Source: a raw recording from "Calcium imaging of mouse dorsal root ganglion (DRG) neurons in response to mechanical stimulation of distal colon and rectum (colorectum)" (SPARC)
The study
The authors image whole DRGs (T12 to S1), ex vivo and still connected to the colorectum, while stimulating it mechanically (distension, mucosal shear) and chemically, to characterise colorectal sensory neurons and locate them.

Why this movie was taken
One of many recordings made to survey ganglia, stimuli and mice. This is the S1 DRG of a male, 20.8 weeks, zymosan group; the file name indicates mucosal shear (fluid flow along the lining). VGLUT2 sensory neurons express GCaMP6f (brighter when calcium rises); only a small share of a ganglion's neurons serve the colon. Top: widefield fluorescence, reduced in size. Bottom, computed by the movie's preparers: same field, aligned, each spot's rise over baseline relative to its surroundings (black none, white 5%), lightly smoothed in space and time. It hides field-wide changes; focus shifts, movement or debris can light it up, and rings or crescents when tissue shifts are probably dust. 175 frames, listed as 0 to 34.8 s, one kept in 12 of 2100, so brief events can be missed. The record's frame rate and pixel size do not fit this file; scale and stimulus onset are not recorded. It may be uneventful.

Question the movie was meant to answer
Do any neurons in this ganglion change calcium during mucosal shear of the colorectum, and if so which, when and for how long?

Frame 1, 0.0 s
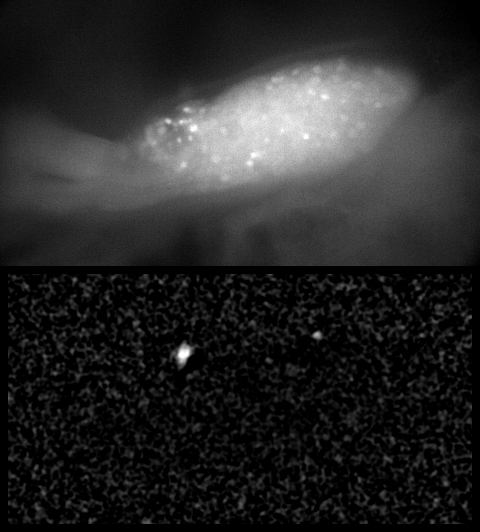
This is a sacral (S1) dorsal root ganglion, a capsule packed with sensory neuron cell bodies. Each neuron sends one axon branch to peripheral tissue and another to the spinal cord. Some S1 neurons reach the colorectum, where mechanically gated channels in their endings can turn force into action potentials. When spikes invade the soma, voltage-gated calcium channels open and calcium enters, so GCaMP6f brightens quickly and fades more slowly as calcium is cleared. The experiment asks whether fluid shear along the mucosa recruits any of these cells; in this mouse, zymosan may have sensitised them.

At the start, most VGLUT2 neurons show no distinct calcium rise. Scattered somata and a cluster at the tapering, nerve-side end are bright in the raw image, but steady brightness may reflect high GCaMP6f expression, resting calcium, damage or depth in the tissue. One small spot of raised signal matches a soma near the ganglion's upper margin, so that neuron may already have elevated calcium, perhaps from spontaneous firing. The larger, elongated signal falls just outside the ganglion beside the cluster, without a clear soma beneath it; it is more probably debris or shifting tissue. With onset unrecorded, neither can be tied to shear.

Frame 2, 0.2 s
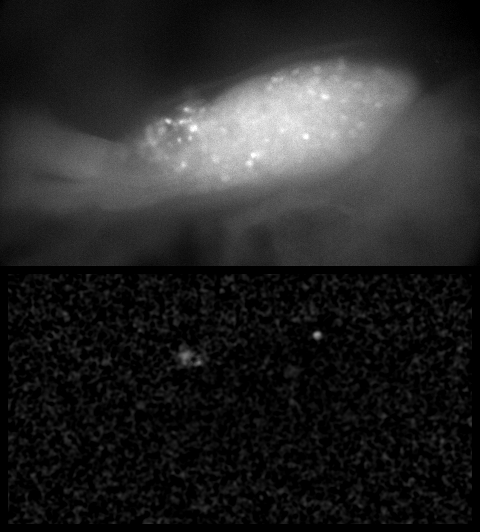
The neuron near the ganglion's upper margin is holding its calcium signal: its spot stays compact, round, soma-sized and on the same cell. Persistence at one soma makes a real calcium elevation more likely than flicker. Continued spontaneous firing could maintain it, or calcium left from earlier spikes may still be clearing through pumps and mitochondrial uptake. No rise from rest has been seen, so it still cannot be called a shear response.

The signal beside the nerve-side cluster behaves differently, dropping sharply and breaking into a diffuse patch and a smaller spot. A calcium transient should fade in place within the outline of its soma, so this change of shape, still just outside the cell-packed region, strengthens the case for drifting debris or shifting tissue. The cluster's own somata keep their steady brightness, and no other VGLUT2 neuron shows a distinct new rise, so there is no sign of wider recruitment yet.

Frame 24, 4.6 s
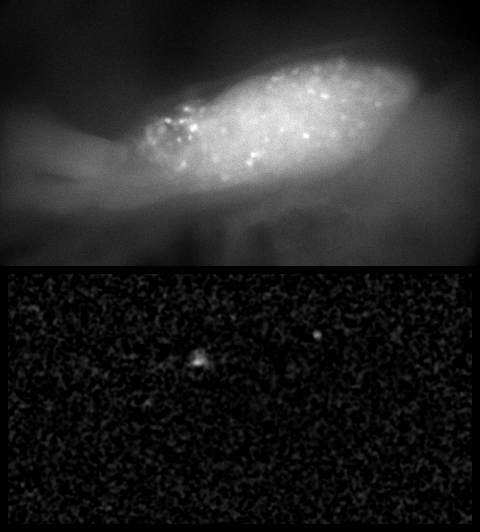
No VGLUT2 neuron shows a clear new calcium rise over these four seconds, so there is still no sign that shear has recruited S1 cells. The neuron near the upper margin keeps its compact, soma-sized signal, easing from about 2% to 1.5%. A single short burst of spikes would probably have faded further with GCaMP6f, so ongoing low-rate firing or slow calcium clearance is possible, but gradual bleaching, slow focus drift or the choice of baseline could look the same.

The whole ganglion lies still until 4.4 s, then is nudged abruptly at 4.6 s by a small fraction of a soma's width. Fluid reaching the colorectum could pull on the nerve this way, so this may mark the start of shear, but nothing in the recording reports it.

The signal just outside the nerve-side cluster sits farther out at 1.0 to 1.8 s, flattens nearer the ganglion by 2.4 s, swings out again at 3.0 s and is back inside by 4.2 s. A soma would stay put, so something physically moving, such as debris or loose connective tissue, fits better. It was already moving before the nudge, so the nudge did not set it off, and its flashes should not be counted as neuronal responses.

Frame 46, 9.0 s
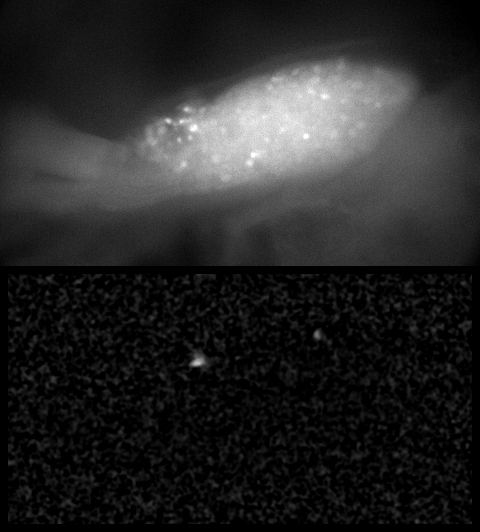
The S1 neurons remain largely quiet: no VGLUT2 soma shows a calcium rise clearly beyond chance, so about nine seconds in there is still no visible recruitment by shear. A faint patch at the cluster's nerve-side edge stays about 1% up until roughly 7 s, but it was present before the 4.6 s nudge and is no larger than chance fluctuations elsewhere. The neuron near the upper margin is down to about 1.4% above its baseline. It has fallen smoothly, with no separate bursts. Calcium being pumped out after earlier firing could do this, but so could bleaching or a slight focus change.

The ganglion does not settle after the nudge; it shifts farther until about 7.5 s and then eases back. Beside the nerve-side cluster, the signal stays flat and compact from 5 to 7 s, collapses to a faint, broken ring as the ganglion reaches its farthest point at 7.4 to 7.6 s, then recovers and broadens by 9.0 s. Because it keeps returning to nearly the same place and shape, freely drifting debris now seems less likely than I suggested. A tethered particle or flap of connective tissue rocking in the bath fits better than calcium cycling in a neuron, and at this moment it may have been moved along with the ganglion.

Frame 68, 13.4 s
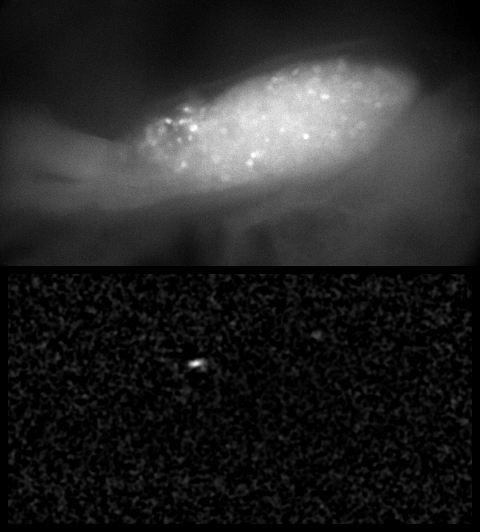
The neuron near the ganglion's upper margin continues to dim. Its spot stays on the same soma, at about 1% above baseline by 13.4 s, down from about 2% at the start. With no fresh rise along the way, this is one slow, nearly straight decline. Calcium left by a burst of firing usually falls fast and then levels off, so a burst that has ended fits poorly. Bleaching of this cell, slow focus drift or a very gradual fall in resting calcium all remain possible. A signal already present at the start and now subsiding gives no evidence of a shear response.

No other VGLUT2 neuron brightens. Beside the nerve-side cluster, the signal swings outward at 9.2 to 9.4 s, leaving a dark area on its ganglion-facing side, and then drops back through a dim patch. From 10.8 s it alternates between a flat, bright wedge nearer the ganglion, at 10.8 to 11.0, 11.8 to 12.2 and 13.2 to 13.4 s, and a broad, dim patch between. Such back-and-forth movement fits tethered tissue or debris rocking in the bath better than calcium in a fixed soma.

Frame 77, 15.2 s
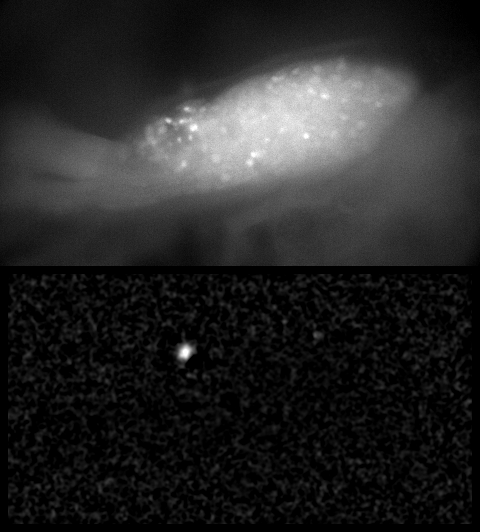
No VGLUT2 soma shows a new, lasting calcium rise, so there is still no visible recruitment of S1 neurons by shear at about 15 s. The neuron near the upper margin dips to about 0.7% at 14.2 s and is back near 0.9% at 15.0 to 15.2 s. That wobble is within the noise around its steady decline, so it is neither a new burst nor a sign that the decline is ending.

Beside the nerve-side cluster, the flat wedge holds until 14.0 s, collapses into a dim ring and patch, then reappears at 15.2 s as a bright, compact spot farther from the ganglion. Its round shape now resembles a soma, but it lies outside the cell-packed region, and the wedge's former place has gone dark. Calcium entry can brighten a neuron but cannot relocate it, so tethered tissue or debris swinging in the bath remains the better explanation.

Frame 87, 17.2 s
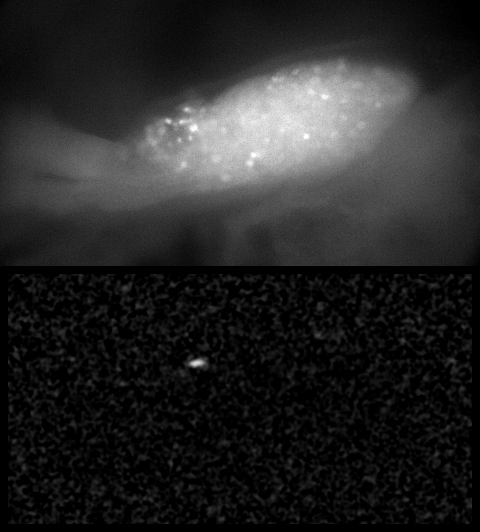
The S1 neurons stay quiet: no VGLUT2 soma develops a lasting calcium rise, so shear still has no visible responder at about 17 s. The neuron near the upper margin has only a faint trace left, about 0.7% above the chosen baseline, and nothing suggests renewed firing. Its fluorescence is still falling at the same rate as before, with no sign of levelling off, so it cannot be said to have reached a resting level.

Beside the nerve-side cluster, the round spot fades by 15.8 s, flares in the same place at 16.2 s, then collapses into a dim patch. By 17.2 s the flat wedge is back, closer to the ganglion. A firing neuron could flash twice in one place, but its calcium would not reappear as a differently shaped patch next door. The 16.2 s flare also has a dark patch and a thin arc on its ganglion-facing side, as expected when an object shifts and leaves its old place darker. Tethered tissue or debris swinging between a few positions therefore still fits best, and the cluster's somata show no matching change.

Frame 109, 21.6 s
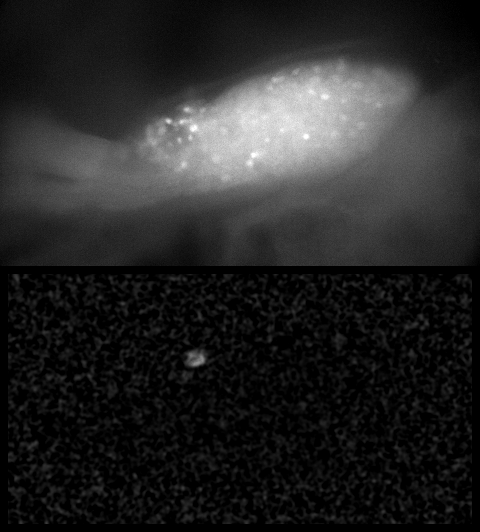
The S1 neurons remain quiet through 21.6 s: no VGLUT2 soma develops a lasting calcium rise, so shear still has no visible responder. The neuron near the upper margin is barely distinguishable from the flicker in the computed signal, but its raw fluorescence relative to its neighbours is still falling in a straight line. It has passed its reference level for this recording, not settled at rest. The other bright somata do not share this fall, so general bleaching does not explain it; a cell-specific bleaching, focus or calcium change could.

Beside the nerve-side cluster, the flat wedge stays bright for about four seconds, until 21.2 s, then is replaced by a broader, dimmer patch with a darker centre. A calcium plateau could last that long, and GCaMP6f, largely kept out of the nucleus, can make a soma look ring-shaped. But that ring should keep the cell's outline during a rise, whereas this patch changes shape within a second and is wider than the neighbouring somata. Tethered tissue or debris resting in one position and then shifting or tilting still fits better, and the cluster's own somata stay steady.

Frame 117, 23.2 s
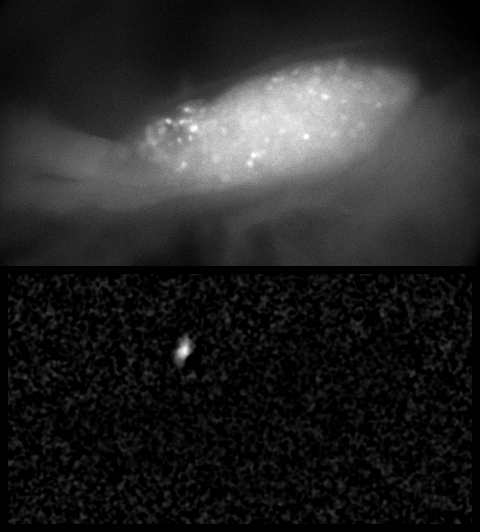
The S1 neurons remain quiet: no VGLUT2 soma develops a lasting calcium rise, and the neuron near the upper margin shows no renewed signal, so shear still has no visible responder at about 23 s.

Beside the nerve-side cluster, the broad patch dims by 22.4 s and the flat wedge returns at 22.6 s. At 23.0 s the wedge and a faint patch farther from the ganglion appear together; by 23.2 s only the outer one remains, bright and elongated, with a dark area on its ganglion-facing side. Two neighbouring cells firing in turn could make one spot fade as another brightens, so the exchange alone does not settle the cause. But both places lie outside the cell-packed region, and throughout the movie so far the raw fluorescence has dropped at the inner place whenever it has risen at the outer one, as it should when one object moves between them. Their brief coexistence may just be temporal smoothing. This repeats the swing seen near 15 s, supporting tethered tissue or debris rather than sensory firing.

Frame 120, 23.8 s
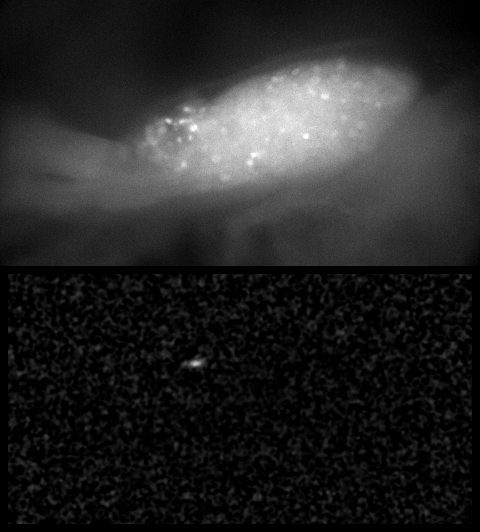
The S1 neurons remain quiet: no VGLUT2 soma develops a lasting calcium rise by 23.8 s, so shear still has no visible responder. A faint speck near the ganglion's upper margin at 23.6 and 23.8 s is barely above the flicker, too weak to show that a neuron there has resumed firing.

Beside the nerve-side cluster, the outer signal persists through 23.4 s, dims to a bent patch at 23.6 s, and gives way to the flat wedge nearer the ganglion at 23.8 s. The dark area on its ganglion-facing side at 23.4 s is replaced by that wedge, completing the return of the outward swing at 23.2 s. Two cells firing alternately could swap brightness, but calcium clearance alone would not leave the quiet site darker than its surroundings. Tethered tissue or debris springing back, perhaps with bath flow, remains the better explanation, and the cluster's own somata stay steady.

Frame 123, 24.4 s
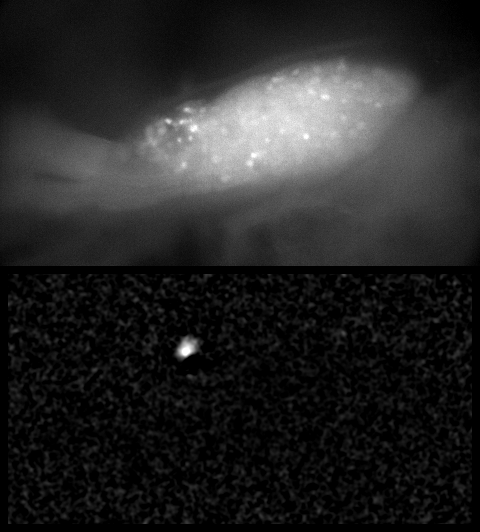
The S1 neurons remain quiet through 24.4 s: no VGLUT2 soma develops a calcium rise that stands above the flicker, and the neuron near the upper margin shows no renewed signal. Shear therefore still has no visible responder.

Beside the nerve-side cluster, the tethered tissue or debris probably swings outward again. The flat wedge nearest the ganglion splits at 24.0 s into two short bands with a dim patch beyond them. By 24.2 s the signal has moved farther out, and at 24.4 s it is a bright, rounded patch, among the strongest so far, with a sharply bounded dark area on its ganglion-facing side where the wedge had been. The fast brightening could suit a spike burst loading a soma with calcium, but the paired loss next door, the position outside the cell-packed region and the steady cluster somata argue against it. Less than a second separates this swing from the last return, so the motion is repeated but not evenly timed.

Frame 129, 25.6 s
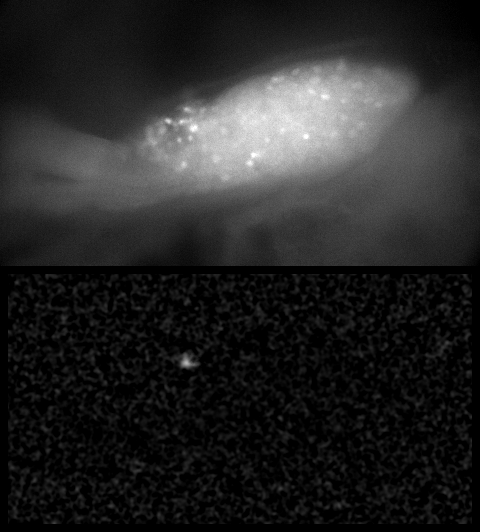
The S1 neurons remain quiet: no VGLUT2 soma develops a calcium rise that stands above the flicker, and the neuron near the upper margin shows no renewed signal, so shear still has no visible responder at 25.6 s.

Beside the nerve-side cluster, the tethered tissue or debris probably settles back toward the ganglion, this time gradually. The rounded outer patch holds through 24.6 s, flattens and dims from 24.8 to 25.2 s, and by 25.6 s is a small, weak patch closer to the ganglion, over part of the formerly dark area. This fast rise and slower fade resembles a GCaMP6f transient more than the earlier swings did. However, calcium clearance should dim a soma in place, not shift its peak as the dark area beside it disappears. The cluster's own somata stay steady.

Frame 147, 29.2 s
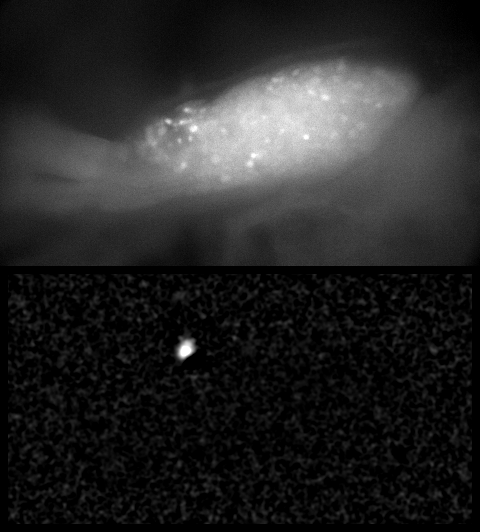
The S1 neurons remain quiet through 29.2 s: no VGLUT2 soma, including the one near the upper margin, develops a calcium rise above the flicker, so shear still has no visible responder. The ganglion has kept shifting by small amounts ever since the nudge at 4.6 s. After a last back-and-forth movement that ends at about 26 s, it only drifts slowly, so if flow was disturbing it, that may have stopped.

Beside the nerve-side cluster, the tethered tissue or debris probably swings twice. The signal is a dim, broad patch at 26.2 s and a flat wedge nearer the ganglion from 26.6 to 27.4 s. It flares farther out at 27.8 s, drops back to the wedge's place by 28.2 s, then moves out again from 28.6 s. By 29.2 s it is a rounded patch at or above 5%, with a sharp dark area on its ganglion-facing side. Measuring each spot against its surroundings can darken the rim of any bright object, but here the darkness is one-sided, covers the wedge's former place and is present in the raw fluorescence too, which fits displacement. A firing soma could brighten this much, but its calcium signal would not travel there from the wedge's position.

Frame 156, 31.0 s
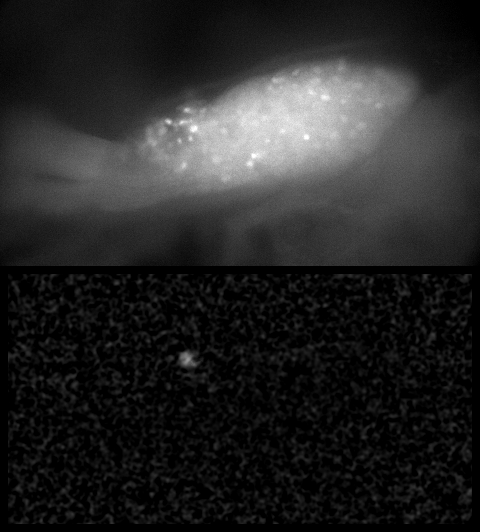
The S1 neurons remain quiet through 31.0 s: no VGLUT2 soma, including the one near the upper margin, develops a calcium rise above the flicker, so shear still has no visible responder.

Beside the nerve-side cluster, the tethered tissue or debris probably swings in, out and partly back again. The bright outer patch at 29.2 s stretches toward the ganglion and dims by 29.8 s, flares farther out at 30.2 to 30.6 s, then weakens and shifts inward, leaving an uneven smudge by 31.0 s. Two spike bursts in one neuron could give two similar peaks, but its calcium should fade within a fixed outline. The cluster's own somata again stay steady. The last three outward peaks follow each other by about 1.2 to 1.4 s on the listed times, but earlier gaps ranged from 1 to about 7 s, so the swings come in irregular runs and show no steady rhythm of the kind a pump or a heartbeat would give.

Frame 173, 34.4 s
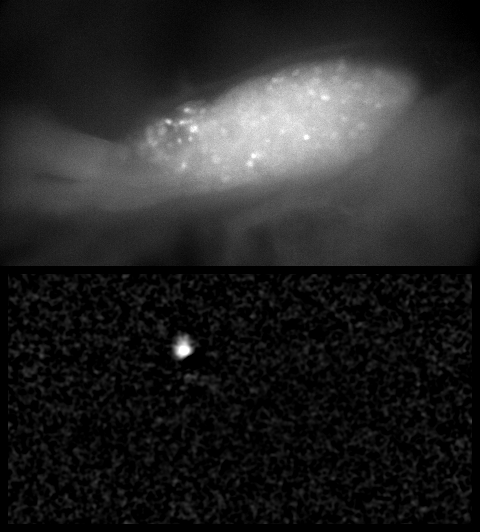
One S1 neuron now shows what is probably a brief calcium transient. A compact spot inside the ganglion, near the bright pair of somata by its lower margin, appears at about 31.4 s, peaks at 32.0 s at roughly 3% above its surroundings in the raw fluorescence, and is gone by 33.0 s. It stays in place, has no dark partner, and is larger than any fluctuation at the other sites tested across the ganglion, and the small tissue shifts at that time do not predict it. A short burst of spikes, with calcium entering quickly and being cleared within about a second, would look like this. No distinct soma stands out there, so the cell may be small or partly out of focus. The same place also brightens briefly in three other recordings of this ganglion, one with shear and two probably with distension, which supports a real, intermittently active neuron. One event, with onset unrecorded, does not show that shear caused it, and no other VGLUT2 neuron joins in.

Beside the nerve-side cluster, the tethered tissue or debris settles as a dim smudge until 32.2 s, swings outward at 32.6 s, weakens by 33.0 to 33.2 s, then saturates the 5% scale again from 33.6 to 34.4 s, farther from the ganglion, with a one-sided dark area facing the cells. The faint smear over the cluster's edge is too diffuse for one soma, so slight tissue movement is likelier than recruitment.

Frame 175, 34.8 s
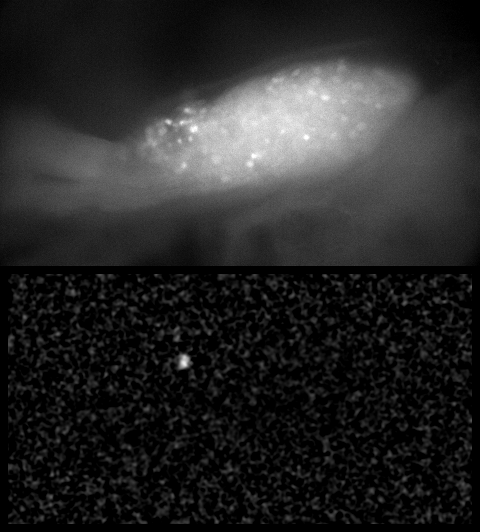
The S1 neurons end the recording quiet. The neuron by the lower margin that flashed at 32.0 s shows no second rise, and no other VGLUT2 soma, including the one near the upper margin, stands above the flicker, which looks stronger in the last frame probably because temporal smoothing has fewer frames there. The faint smear over the nerve-side cluster's edge weakens by 34.8 s, leaving no sign of a responding soma.

Beside the cluster, the tethered tissue or debris probably swings back. Its outer patch weakens at 34.6 s, and by 34.8 s a smaller, dimmer spot lies closer to the ganglion, over part of the formerly dark area. Calcium clearance would dim a soma in place.

Overall, the best neuronal signal is that single brief transient at about 31.4 to 33.0 s. The upper-margin cell's signal was a steady decline that ran through the whole recording without levelling off, and it repeats at the same rate in a distension recording whose file name gives the same layer, so it is probably not the end of a burst of firing. This movie therefore shows one active neuron but no convincing shear response. Few S1 neurons serve the colon, and weak, brief or out-of-focus responses could be missed, so it does not show that shear-sensitive neurons are absent.

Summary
Sensory neurons of the S1 ganglion carry signals from peripheral tissue, including the colorectum, to the spinal cord. Force on their endings can trigger spikes; when these invade the soma, calcium enters and GCaMP6f brightens, then fades as pumps and organelles clear the calcium.

Here the VGLUT2 neurons stayed largely quiet. One small site near the bright pair of somata by the lower margin brightened from about 31.4 to 33.0 s, peaking at 32.0 s at roughly 3%. It is compact, fixed in place and larger than any fluctuation at the other sites tested, so it is probably a brief calcium transient in one neuron. One soma near the upper margin dimmed by about 5% relative to its neighbours over the whole movie, in a straight line that passed out of the computed signal between about 21 and 24 s. No other bright soma did this.

The strongest signal lay just outside the nerve-side cluster. It switched irregularly between a flat inner wedge (13.4, 17.2 to 21.2 s) and an outer patch (9.4, 15.2, 24.4, 27.8, 29.0, 34.4 s). Tethered tissue or debris rocking there fits better than calcium in a fixed soma: the inner place dims as the outer one brightens, and the same thing happens at the same place in three other recordings of this ganglion.

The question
One neuron probably changes calcium: the lower-margin cell, once, for about 1.5 s around 32.0 s. Nothing ties it to shear. The ganglion is still until 4.4 s, is nudged at 4.6 s and keeps shifting until about 26 s, which may mark the flow, but this is a guess; on that reading the transient came about 6 s after flow ended. The same site also flashed in another shear recording and in two probable distension recordings of this ganglion. A cell driven by both stimuli would be muscular-mucosal, a class not found in S1 in an earlier survey of mouse colorectal afferents (PMC6513768), so spontaneous firing is at least as likely.

The upper-margin neuron's decline and the signal beside the nerve-side cluster should not be counted as responses. The movie answers only partly. A strong, lasting response in the visible somata is unlikely, and longer-lasting rises are plain in an L6 recording prepared the same way, but stimulus onset is unknown, the time scale is uncertain, and brief, weak, deep or field-wide changes could be missed.

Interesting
1. The lower-margin neuron is active in all four recordings of this ganglion examined, whichever stimulus was used. It may be a spontaneously firing cell, perhaps sensitised by zymosan. Confidence is fairly high that it is a real neuron and low on what drives it. Unstimulated recordings, repeated shear with a logged onset, and lidocaine on the nerve (which silences spontaneous activity arriving from inflamed tissue in another ganglion, PMC11017743) would separate the possibilities. By contrast, a cell near the lower edge toward the nerve reached about 6 to 9% in the two probable distension recordings but showed no comparable rise here.

2. The upper-margin neuron's steady decline occurs at the same rate in a distension recording named as the same layer, starting there from a higher level. If that recording came first, one slow fall ran across both. Cell-specific bleaching or a slow fall in resting calcium would do this; recovery from a burst would not. A calcium-independent reference fluorophore and recordings with longer dark gaps would distinguish them.

3. The rocking structure may be loose capsule or connective tissue moved by perfusion or, more speculatively, by the colon pulling on the nerve. Confidence is high that something tethered moves and low on what drives it: it swings before the 4.6 s nudge and keeps no steady rhythm. Pausing perfusion and filming the colon simultaneously would help.

